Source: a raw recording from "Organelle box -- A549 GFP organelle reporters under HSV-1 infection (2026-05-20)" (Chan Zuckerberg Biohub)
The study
Live A549 human lung adenocarcinoma cells, each well carrying one GFP-tagged organelle marker, are filmed uninfected or infected with mCherry-tagged herpes simplex virus 1 (HSV-1) at MOI 3. The marker here is GOLGA2, for the Golgi apparatus.

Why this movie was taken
It is one uninfected control field (well A2, one of 9 control fields), for comparison with 16 infected fields (well B2); fields of one well may overlap and are not independent replicates. Four panels of one field: top left, GFP-GOLGA2; top right, label-free phase, one plane; bottom left, the virus's mCherry channel, one plane, no virus being added here; bottom right, Hoechst (DNA), one plane. Spinning-disk confocal, 0.349 µm per pixel. Only 8 frames, 3 h apart, at 0 to 21 h on the clock of virus addition to the infected wells; cells can move, divide or detach unseen between frames. GFP is a maximum projection that may not span the cells' whole depth. Fluorescence is reduced in size, at fixed contrast with gamma 0.7; the brightest parts can saturate. No correction for bleaching, drift or focus was added. Nobody chose this field for what it shows, so it may be uneventful.

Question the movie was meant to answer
In cells without virus, do the Golgi marker's distribution, the nuclei and the cell layer change over 21 h, and if so how?

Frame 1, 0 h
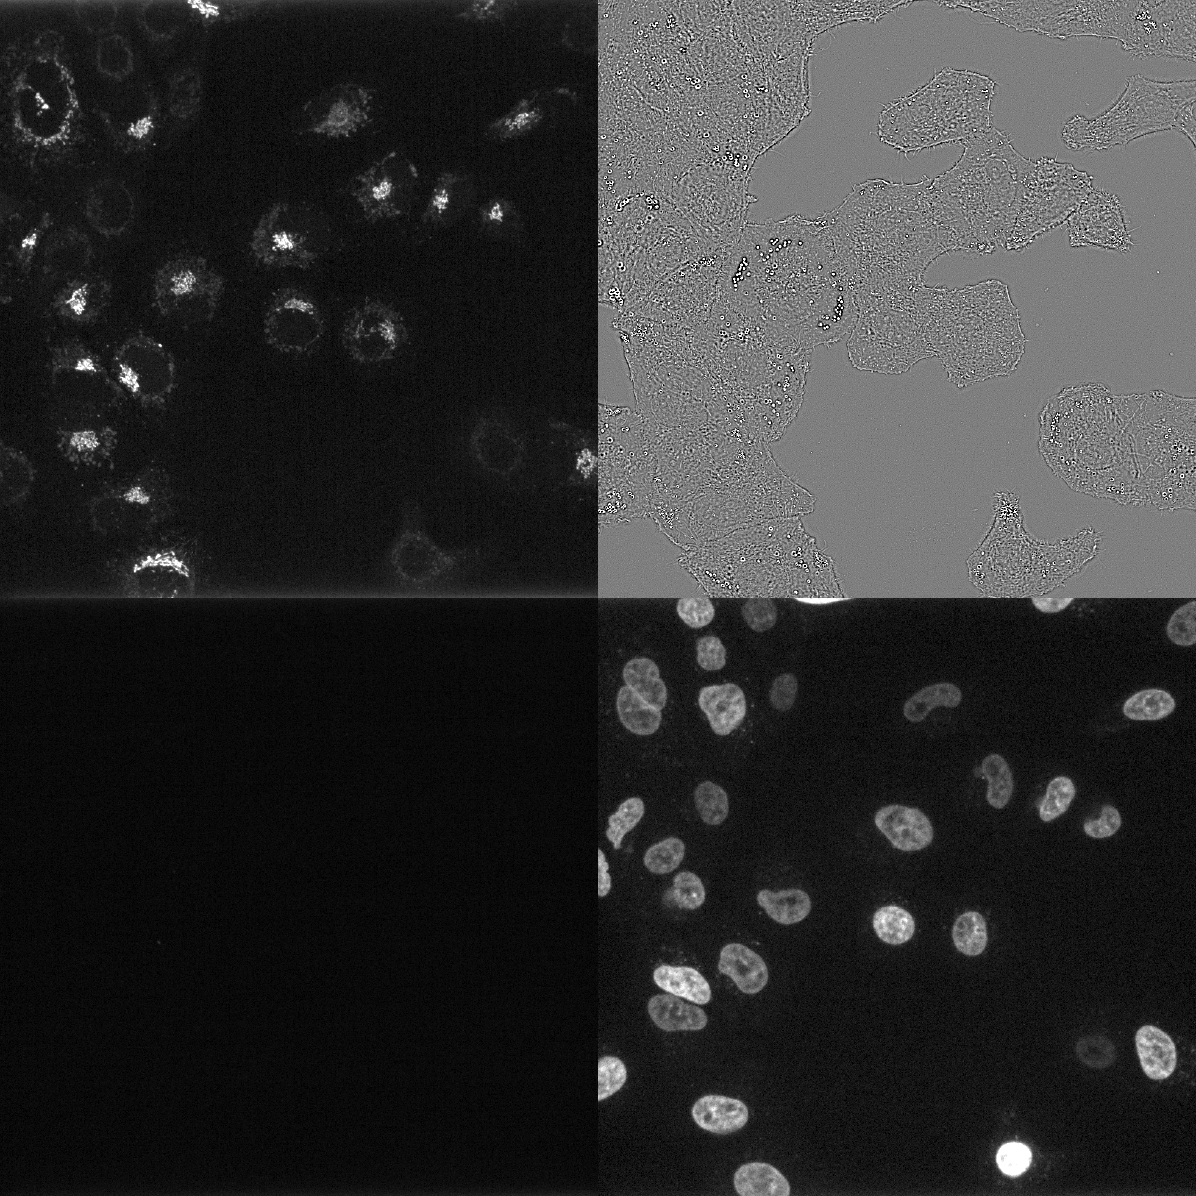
These A549 lung epithelial cells keep their Golgi as a ribbon of linked cisternal stacks beside the nucleus. From other work, dynein carries Golgi membranes along microtubules toward the centrosome, while GOLGA2 (GM130), a cis-Golgi matrix protein, helps tether incoming vesicles and link stacks. The ribbon is known to come apart at mitosis and re-form afterwards, and HSV-1 can disperse it, so this uninfected well tests how much the Golgi, nuclei and cell layer change on their own.

At the start, most cells with clear GFP-GOLGA2 signal hold it in one compact cluster on one side of the nucleus, several in the concavity of a kidney-shaped nucleus, as expected for interphase. Organization varies, though: one cell at the lower edge has an arc along its nucleus, and a large cell with a lobed or multiple nucleus has elements all around it. Others show only faint perinuclear rings, probably low expression or background rather than a dispersed Golgi.

Most nuclei are smooth, with dark nucleoli, and none is clearly mitotic. One small, round, intensely Hoechst-stained nucleus may be condensed and dying, although its cell is still spread. The cells form a flat, incomplete sheet with free edges and open substrate to move into, and no mCherry signal is evident above background.

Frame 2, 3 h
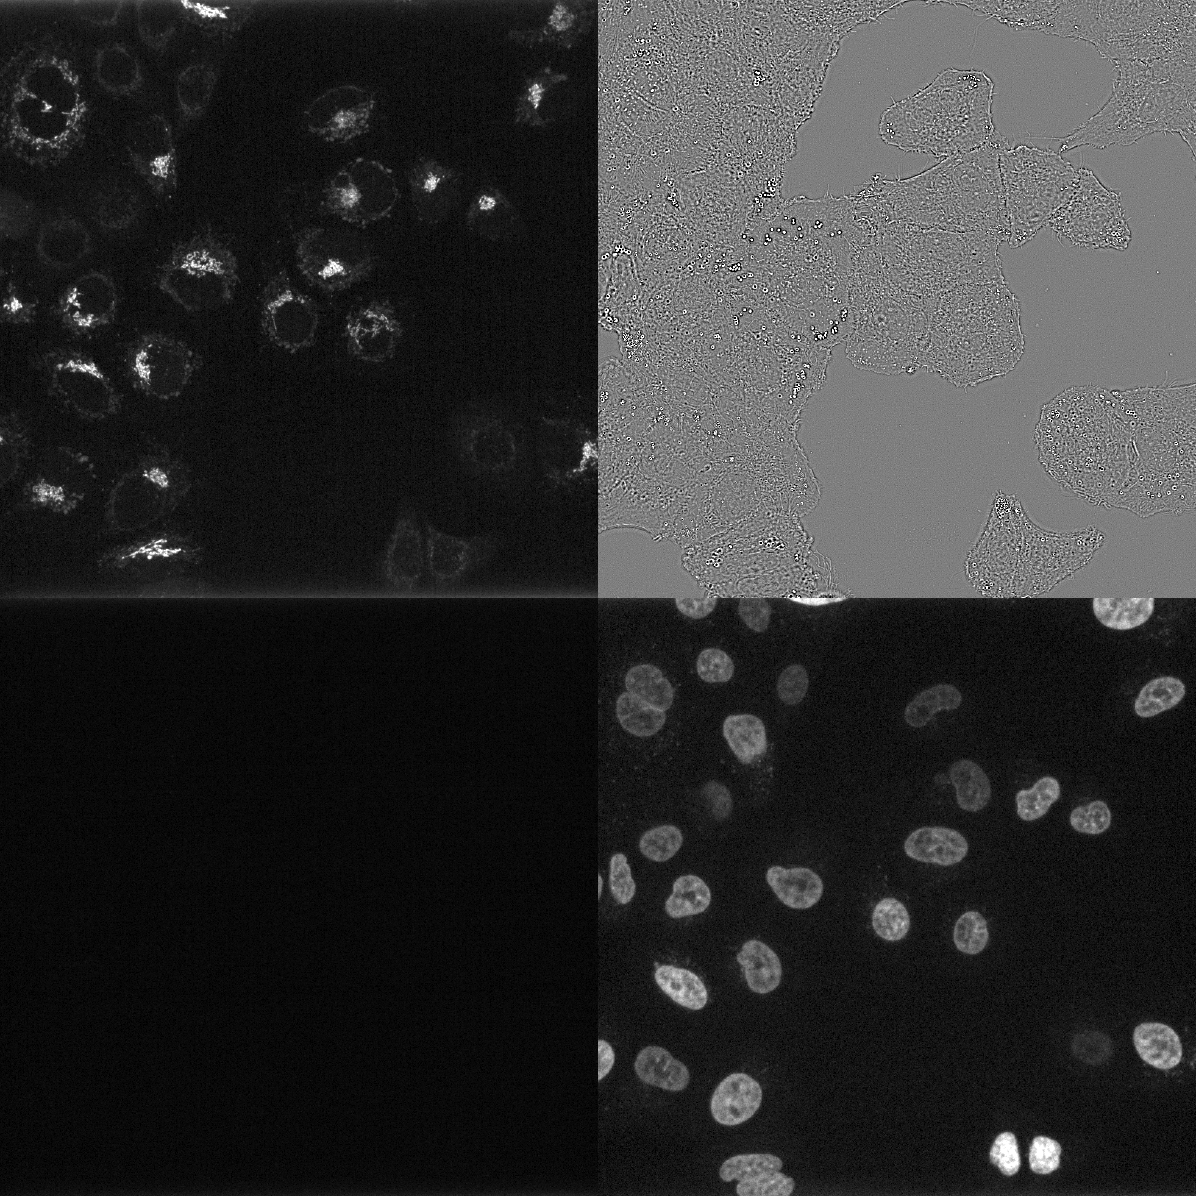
The small, intensely Hoechst-stained nucleus that looked possibly dying has been replaced by two similarly bright, compact nuclei side by side, each with its own faint GFP-GOLGA2 rim in a still-spread cell. That corrects the earlier note: the cell most likely passed through mitosis unseen, so the round nucleus was probably G2 or early prophase. Whether cytokinesis is complete is unclear, since no definite boundary separates the daughters. Nuclear fragmentation fits less well with two equal, smooth nuclei.

Elsewhere the Golgi keeps its perinuclear, one-sided position and travels with its nucleus, as in the lower-left cell that has moved away from its neighbour. Its shape is nonetheless dynamic: several clusters now extend as arcs or looser networks, showing that ribbons remodel without virus. Rotation of cells could contribute in projection.

The sheet is also rearranging: cells in the central group have spread to fill the notch between them, and the upper-right cells now reach that group, probably by lamellipodial crawling. mCherry remains at background.

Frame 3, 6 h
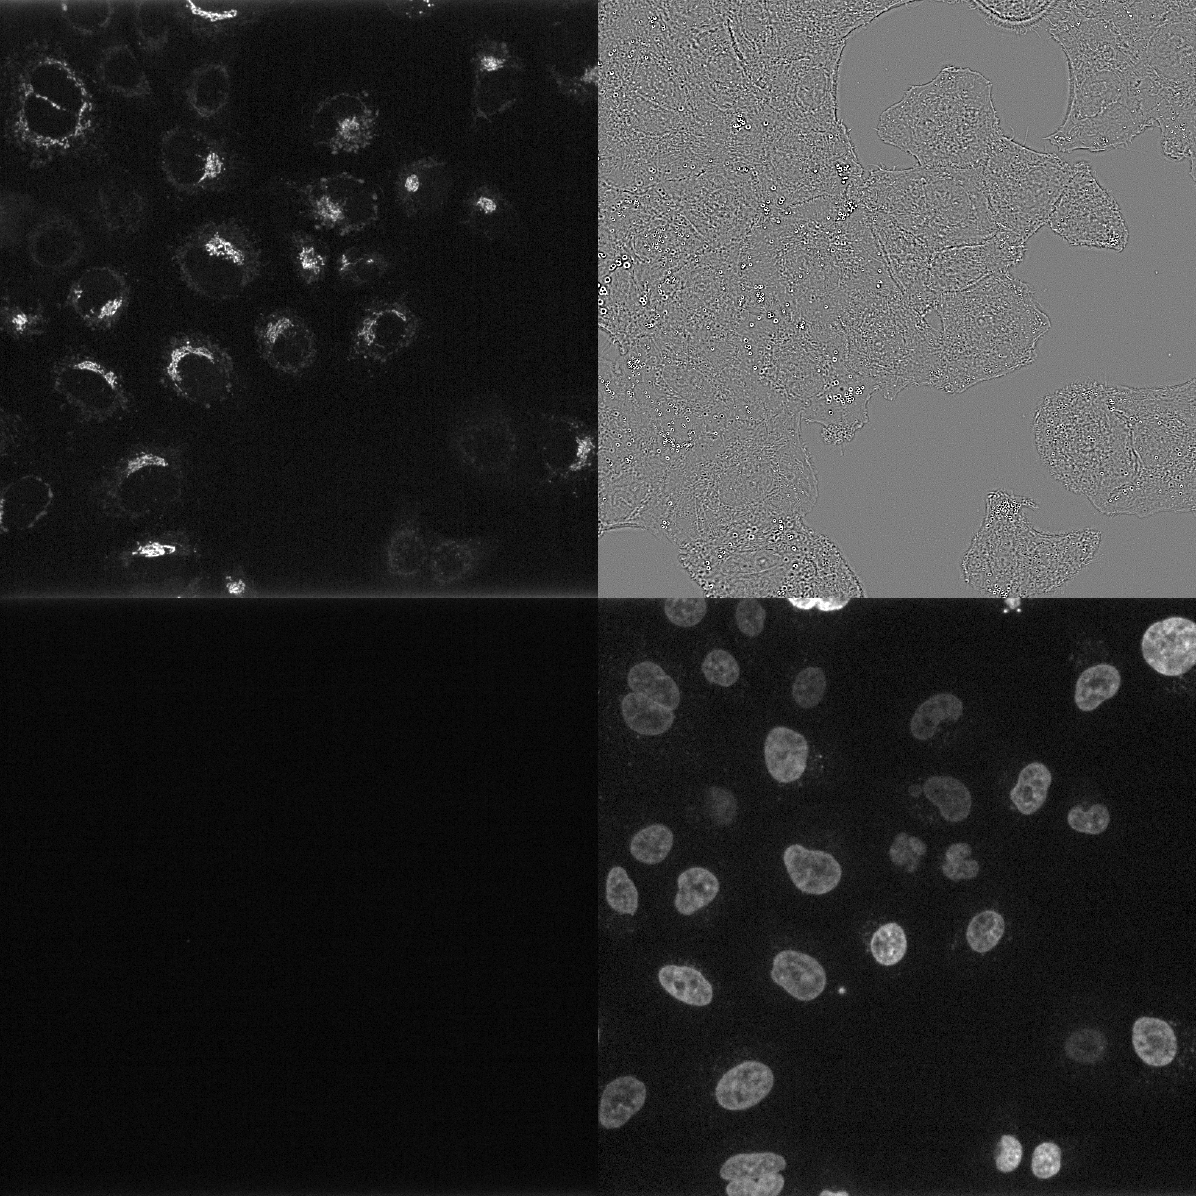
A second cell has divided unseen: the central cell that held one oval nucleus and one compact Golgi at 3 h is now two small, lobed, dimmer nuclei, each with its own GFP-GOLGA2 cluster. The lobing suggests nuclei still rounding out in early G1. In other cells the ribbon disperses at mitosis and is rebuilt in each daughter; here only the outcome is visible, one cluster compact and its sister looser. A phase boundary suggests the daughters are separating.

The earlier pair of daughter nuclei stain about half as strongly yet have not enlarged. Most undivided nuclei dimmed too, by up to about a third, so general loss of Hoechst signal contributes; chromatin decondensation may add to it. At the upper edge, a rounded cell with clumped Hoechst and scattered GOLGA2 puncta could be mitotic or dying.

Ribbons keep remodelling, several looser networks tightening into one-sided arcs, so the loosening was reversible. In the large cell, GOLGA2 still lines the cleft between two nuclei, as it has from the start, though the patch there has thinned to a line; its persistence supports binucleation. Cells spread further into the central notch; mCherry stays at background.

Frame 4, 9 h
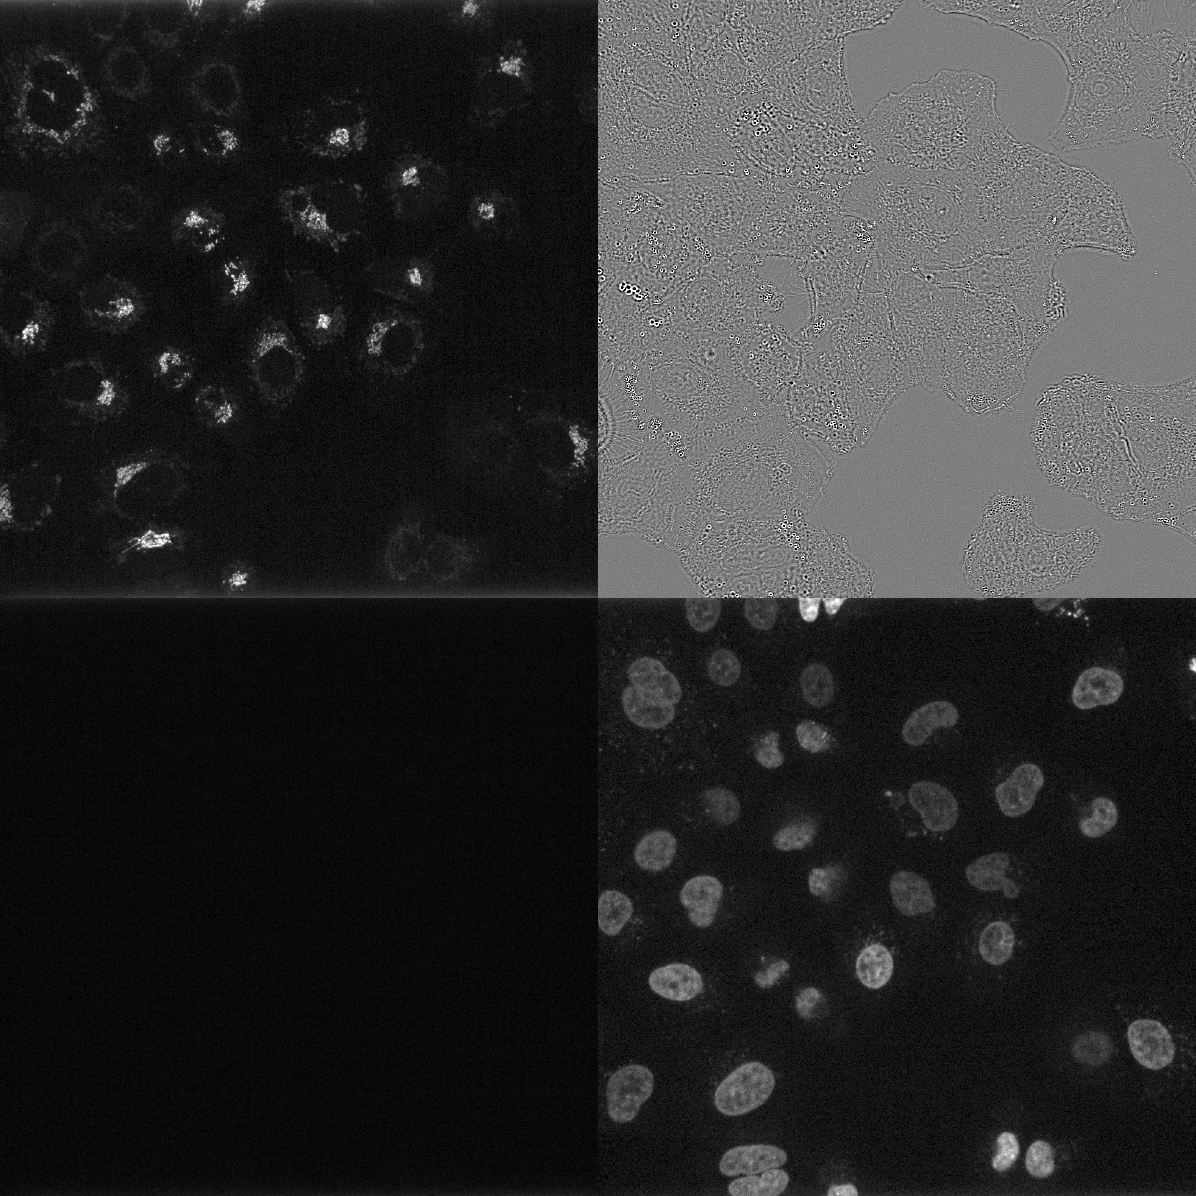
Three more cells in the left-central group have divided unseen. Three of the largest nuclei at 6 h, probably in G2, are each replaced by two small, irregular nuclei, proliferation rather than nuclear breakdown. All six presumed daughters hold a GFP-GOLGA2 cluster beside the nucleus, some clumpy, so Golgi membrane has been shared out and gathered again within 3 h; the ribbon's disassembly itself fell between frames. A fourth cell, cut by the upper edge, has probably divided too: its single Golgi band is now two clusters flanking two nuclear tips, although a pair of nuclei sliding into view is possible.

The central pair from the previous interval supports the early-G1 reading: their nuclei have enlarged and mostly smoothed, one still lobed, and the looser sister Golgi is now compact. The lower-right pair remains small.

Near the new daughters, a gap has opened in the sheet, perhaps as cells rounded, pulled on neighbours and have not yet fully respread. Elsewhere cells advance into the notch, and the upper cell now touches its neighbours on the left. The rounded cell at the upper edge has given way to spread cytoplasm with a compact Golgi, Hoechst specks beside it and the edge of a dim nucleus; if this is the same cell, some of the earlier clumps may have lain outside the nucleus. mCherry stays at background.

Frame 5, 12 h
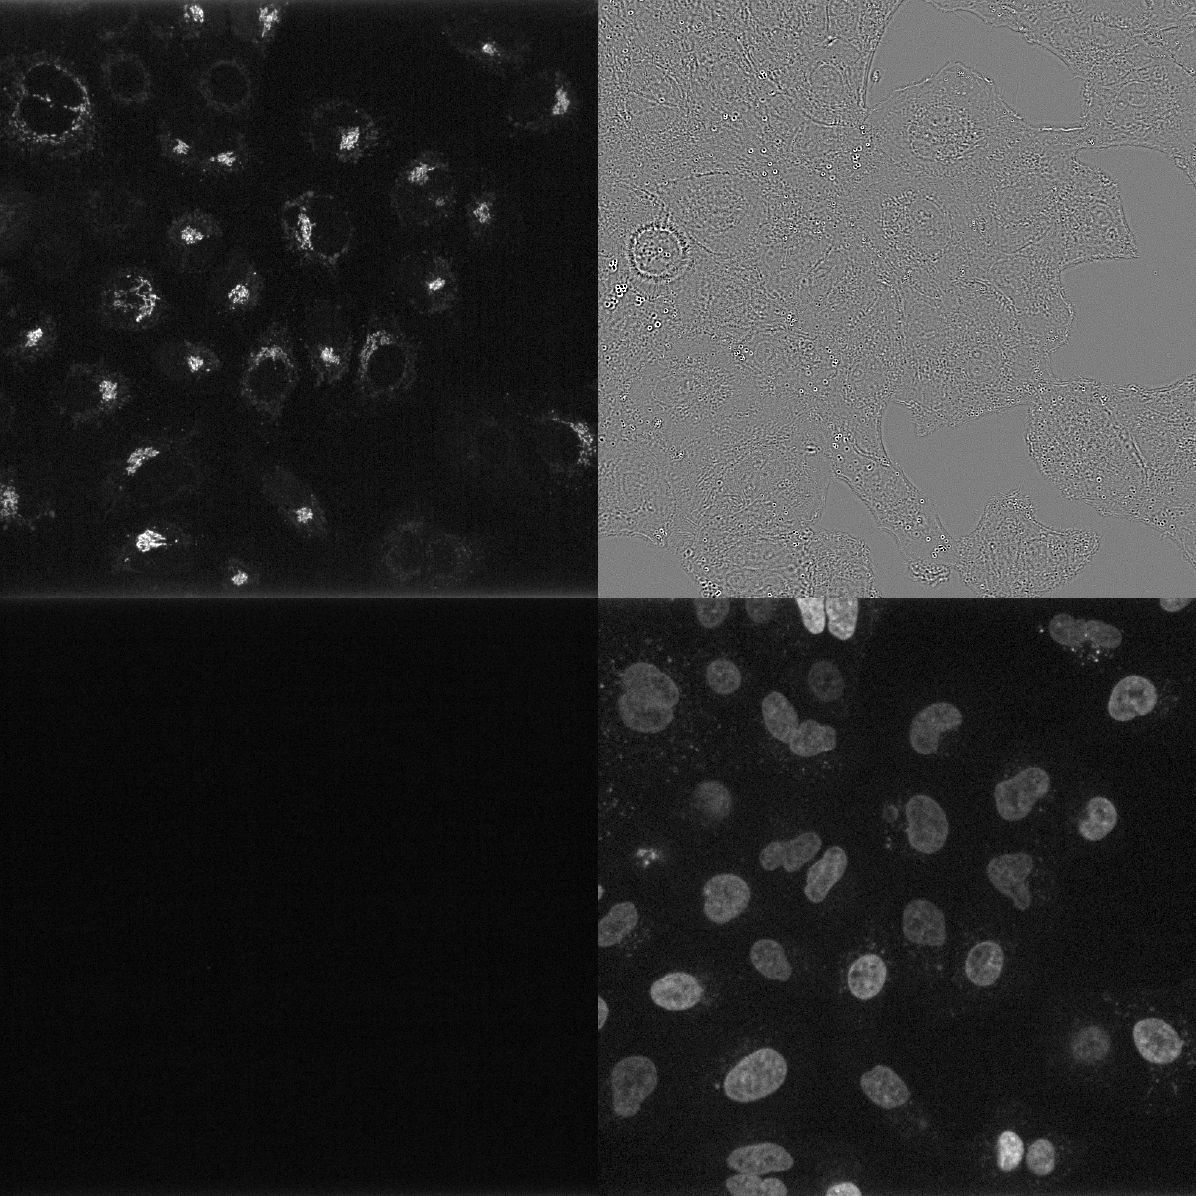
The daughters from the earlier burst have moved further into G1. All six nuclei are now larger, by about 40% in mean outline area, and smoother-edged, one still lobed, and each keeps a mostly compact GFP-GOLGA2 cluster, so Golgi reassembly looks complete. One daughter of the lowest pair has apparently crawled about 40 µm away from its sister. It is now elongated across open substrate, with its Golgi ahead of the nucleus on the leading side. In other migrating cells this placement can help direct secretion forward; here it is only a correlation, and epithelial cells lacking GM130, whose Golgi and centrosome are apart, still close a wound at a normal rate (PMC6464164).

The gap near these daughters has closed, supporting the view that it was temporary rounding. Spreading cells have broadened their contact with the upper-right group and now reach the lower-right one.

A left-hand cell with little GOLGA2 signal has rounded up, its oval nucleus replaced by small Hoechst clumps: mitosis or death, and one plane cannot decide. Beside it, a compact Golgi has opened into a loose network, perhaps ordinary remodelling or G2 unlinking. The small lower-right nuclei still share one outline, making binucleation likelier. mCherry stays at background.

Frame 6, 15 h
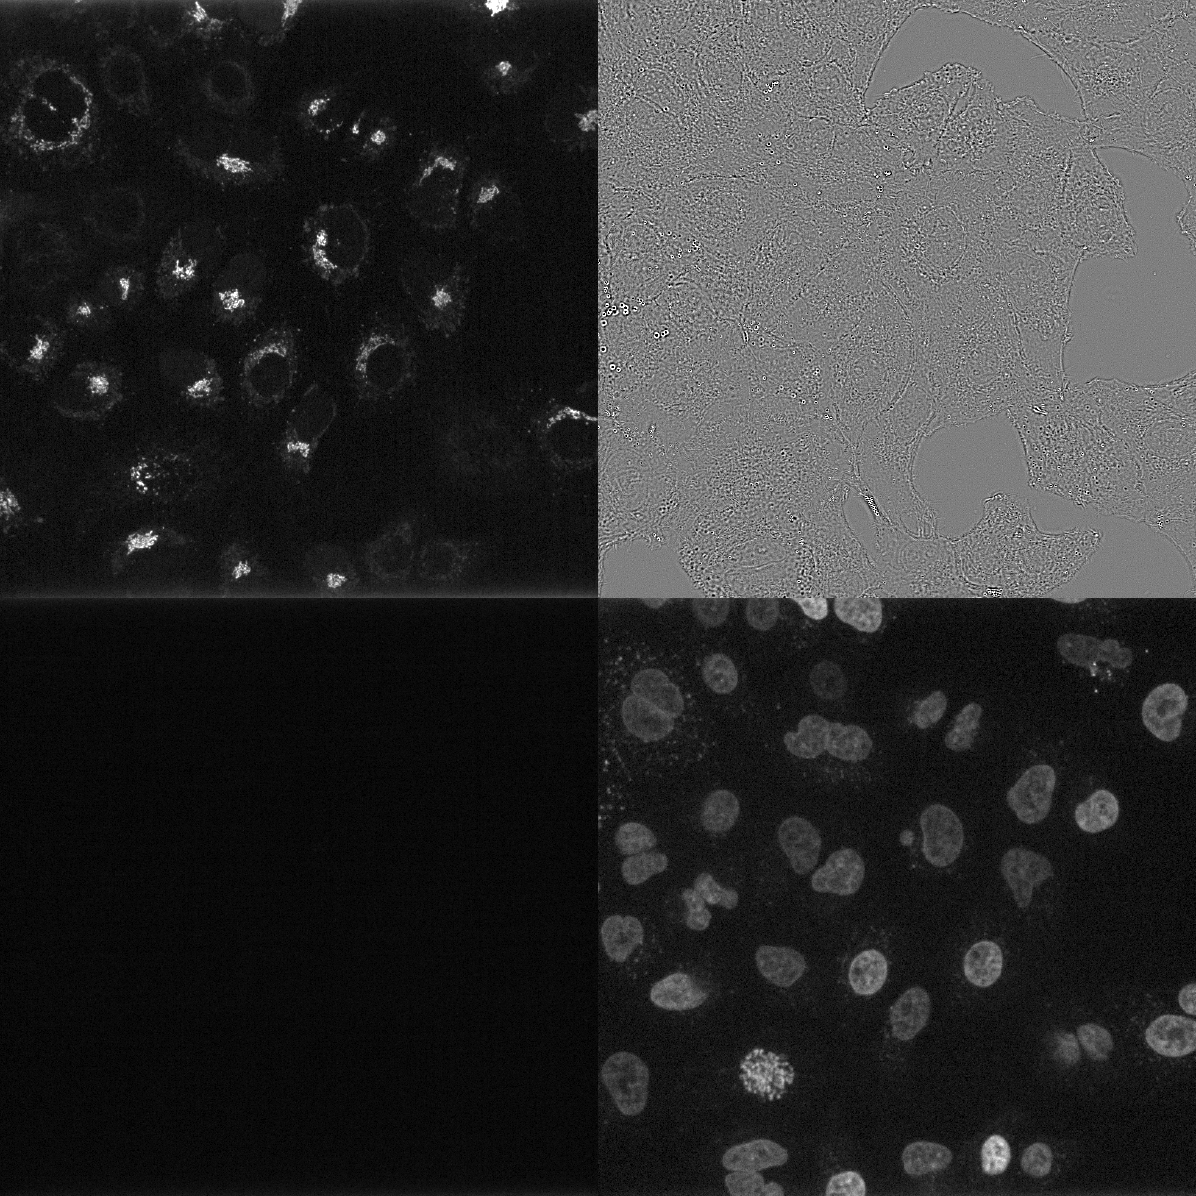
A cell caught entering mitosis now shows directly the Golgi disassembly that earlier divisions hid. In the lower left, a large nucleus has condensed into a rosette of separate chromatin pieces, typical of late prophase or prometaphase. Its one-sided ribbon has broken into GFP-GOLGA2 puncta, scattered around the chromatin but still densest on the original side, although the cell remains spread. In other cells, CDK1 phosphorylates GM130 and releases its partner p115 as the stacks disassemble (PMC9263219), so dispersed GOLGA2 alone does not indicate infection.

Four cells have divided unseen. The rounded left-hand cell was probably mitotic: two smooth nuclei now occupy its place. Its neighbour with the loosened ribbon has become two irregular nuclei, each with a small compact cluster, favouring G2 unlinking. An upper central cell has divided too, leaving a fragment between its daughters' clusters. In the lower right, the dim single nucleus of a weakly labelled cell has apparently become two.

Another paired nucleus now abuts its partner above one shared Golgi instead of two, possibly through cytokinesis failure, though overlapping cells could look similar. The migrating daughter has apparently advanced with its Golgi still ahead. mCherry stays at background.

